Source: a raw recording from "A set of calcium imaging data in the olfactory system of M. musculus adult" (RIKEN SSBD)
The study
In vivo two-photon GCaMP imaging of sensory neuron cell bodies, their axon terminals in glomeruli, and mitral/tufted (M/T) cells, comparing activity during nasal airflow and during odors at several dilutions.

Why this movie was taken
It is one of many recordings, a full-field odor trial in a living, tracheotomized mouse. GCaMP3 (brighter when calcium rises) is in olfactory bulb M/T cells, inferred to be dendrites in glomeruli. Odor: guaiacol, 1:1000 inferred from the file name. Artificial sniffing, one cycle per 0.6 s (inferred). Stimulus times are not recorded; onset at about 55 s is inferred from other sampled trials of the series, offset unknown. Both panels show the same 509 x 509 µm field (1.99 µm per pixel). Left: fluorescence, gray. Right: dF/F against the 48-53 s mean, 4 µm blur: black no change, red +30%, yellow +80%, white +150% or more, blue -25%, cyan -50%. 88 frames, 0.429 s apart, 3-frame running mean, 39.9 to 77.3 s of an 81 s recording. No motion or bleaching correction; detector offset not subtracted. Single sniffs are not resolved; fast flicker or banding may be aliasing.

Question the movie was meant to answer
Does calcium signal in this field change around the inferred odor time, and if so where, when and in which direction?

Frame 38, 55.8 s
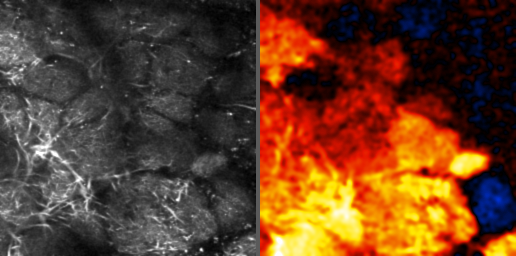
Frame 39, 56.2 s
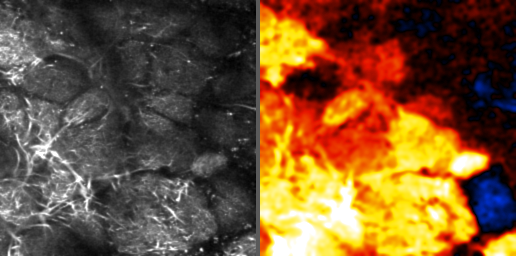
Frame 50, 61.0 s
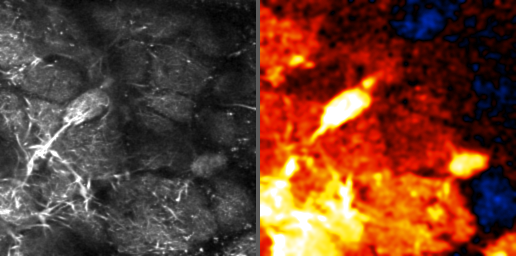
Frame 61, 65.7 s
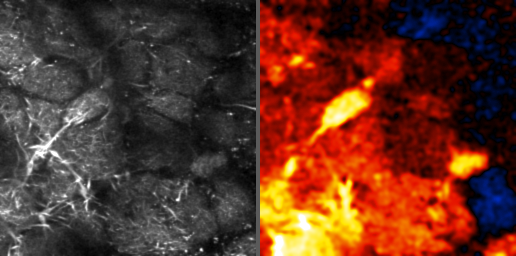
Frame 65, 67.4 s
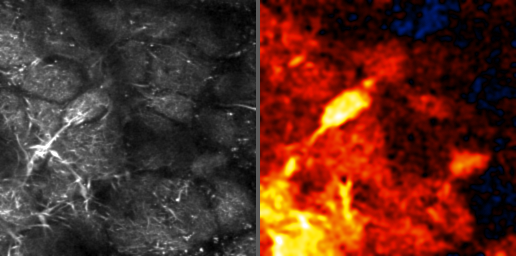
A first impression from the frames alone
Late-starting, very strong response that outlasts offset and decays together with its trunk. The frames show the oval rising about 0.5-0.8 s after the lower glomeruli, passing +150% by about 58 s, ignoring the 67.4 s step and fading smoothly to about 75 s with its trunk in parallel. A weakly driven glomerulus would be expected to be late but small, so late, large and prolonged together is unusual. Early inhibition followed by release, slow recurrent build-up or slow receptor unbinding are possible (inference). The delay is close to one 0.6 s sniff, so the cells may need a second inhalation.

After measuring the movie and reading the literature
One glomerulus responds late, strongly and outlasts odor
In one mouse smelling guaiacol, an oval cluster of output-neuron dendrites lit up roughly half a second after most neighbours, became bright, and stayed lit for seconds after most neighbours switched off, in both trials that could be checked; a second cluster at the left edge did much the same, so the oval is not unique.

What could not be tested comes first: no sensory-terminal recording, other odor, dose or sniff period was available, so the cause of the delay is open. The evidence is one oval in one field, in 2 of 2 guaiacol trials.

Guaiacol drives most of the lower field almost at once. With a surrounding ring subtracted, the oval is silent while its neighbours climb, then rises over frames 38 to 42 to about twice its baseline. Corrected for scan row, it is half-risen at 56.6 s, against 55.9-56.1 s for seven other strong areas. Averaging and line scanning could fake a lag, so I undid both. The first response appears in the bottom rows of one scan, which fixes the scan direction. In the next scan, upper-left glomeruli imaged before the oval are already bright while it is not. First rise is thus 0.2 to 0.65 s after the first responders.

The response is large (about +200%), but three other areas are larger, and size and latency are unrelated elsewhere (r = 0.08).

When the neighbours collapse at 67.4 s the oval does not. It stays level or rises slightly, then decays with a time constant of 2.2 s. The same indicator lets the lower tufts fall to baseline within about 1.3 s, so GCaMP3 does not set this decay. The process from the oval to the bright knot follows it closely (r = 0.99). Beyond the knot the branch stays bright about three times longer and is a different element.

The recheck went against uniqueness. The left-edge area and its branch are also late, strong and even more prolonged, so 2 of 9 strong areas share the pattern. A weak early area also stays up after offset, so lateness and persistence do not always go together.

Trial 7 has independent noise and reproduces timing, size, small offset rise and trunk. In this mouse the time course is therefore stable over two trials.

I favour slow, glomerulus-specific excitatory drive, from sensory neurons, glomerular circuitry or both (inferred). The small offset rise, with a clearer one in the round glomerulus above, hints that active neighbours held both down; no early dip supports it. A second-inhalation rule is allowed by the delay, but the rise is graded and sniff times are unknown.

The source paper was not found, and Fig. S4 may show this recording. Homma 2019 already reports glomerulus-specific onset and persistence, and glutamate onto M/T dendrites shows the same variety. What remains new is only this example.

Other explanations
1. Early inhibition then release (0.25 as main cause). For: small raw rise at offset in 2 of 2 trials (+0.05, +0.08) while early neighbours collapse, and the round glomerulus above rises at the same time (+0.16, +0.13). Against: no dip before the rise (0.02, -0.01 in frames 36-37), though a low baseline could hide one.
2. Waiting for a second inhalation (0.1 as sole cause). For: first rise 0.2-0.65 s after the first responders allows one 0.6 s cycle. Against: the signal climbs over about three scans. Sniff times are unrecorded, so it is untested.
3. Artefact of running mean, scan order, drift, indicator lag or neighbour glow (<0.05). Against: earlier-scanned upper-left glomeruli rise first; drift at most 0.1 px; ring subtraction keeps the delay; 7 other strong areas with the same indicator rise and fall faster.
4. Tuft of one or few tufted cells rather than a glomerulus: not excluded by one plane, and compatible with any of the above.

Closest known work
Nearest: PMC6397951 (Homma 2019, opened, passages read). Same: odor-evoked calcium with glomerulus-specific onset and rise time; some glomeruli persist after odor and some rise slowly. Differs: juxtaglomerular cells with latencies within about 150 ms, and mixed cell types in wide-field maps.
PMC8059884 (opened, passages read). Same: glutamate onto M/T dendrites shows prolonged increases returning slowly after offset and slow facilitating rises, varying between glomeruli for one odor. Differs: the passages read do not single out late plus large plus prolonged.
PMC6597857 (opened, passages read): M/T responses to one artificial inhalation vary in latency and duration beyond sensory input; fast inhibition proposed for late ones. Differs: single inhalations.
PMC4219419 (opened, passages read): slow rise and decay, delayed peaks and off-responses to 15 s odor, in somata.
PMC6768483 (opened, passages read): sensory glomeruli where the region of largest responses is the slowest, for methyl valerate.
PMC8578712 (opening of abstract only): direct versus circuit glutamate drive.
Left as new: only this particular glomerulus-odor example, with its trunk segment following it.

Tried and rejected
Could processing produce it? The 3-frame mean smears onset by about one frame but acts alike on all pixels; undoing it leaves the delay. Scan order was corrected. The excerpt covers the whole event apart from the final return of the left edge. Drift, duplicate trial and neighbour glow were rejected.
My own claims narrowed on recheck: "only the oval is late and strong" depended on a cutoff and is withdrawn; the offset bump is small in the raw trace; "oval and whole trunk decay together" holds only up to the knot.
Limits: 8-bit display values with gamma inverted; detector offset unknown, so dF/F sizes are approximate; 4% of pixels in the oval box and up to 15% in the trunk box clip, compressing the trunk; areas were drawn by hand; recursive unmixing is valid only near onset.

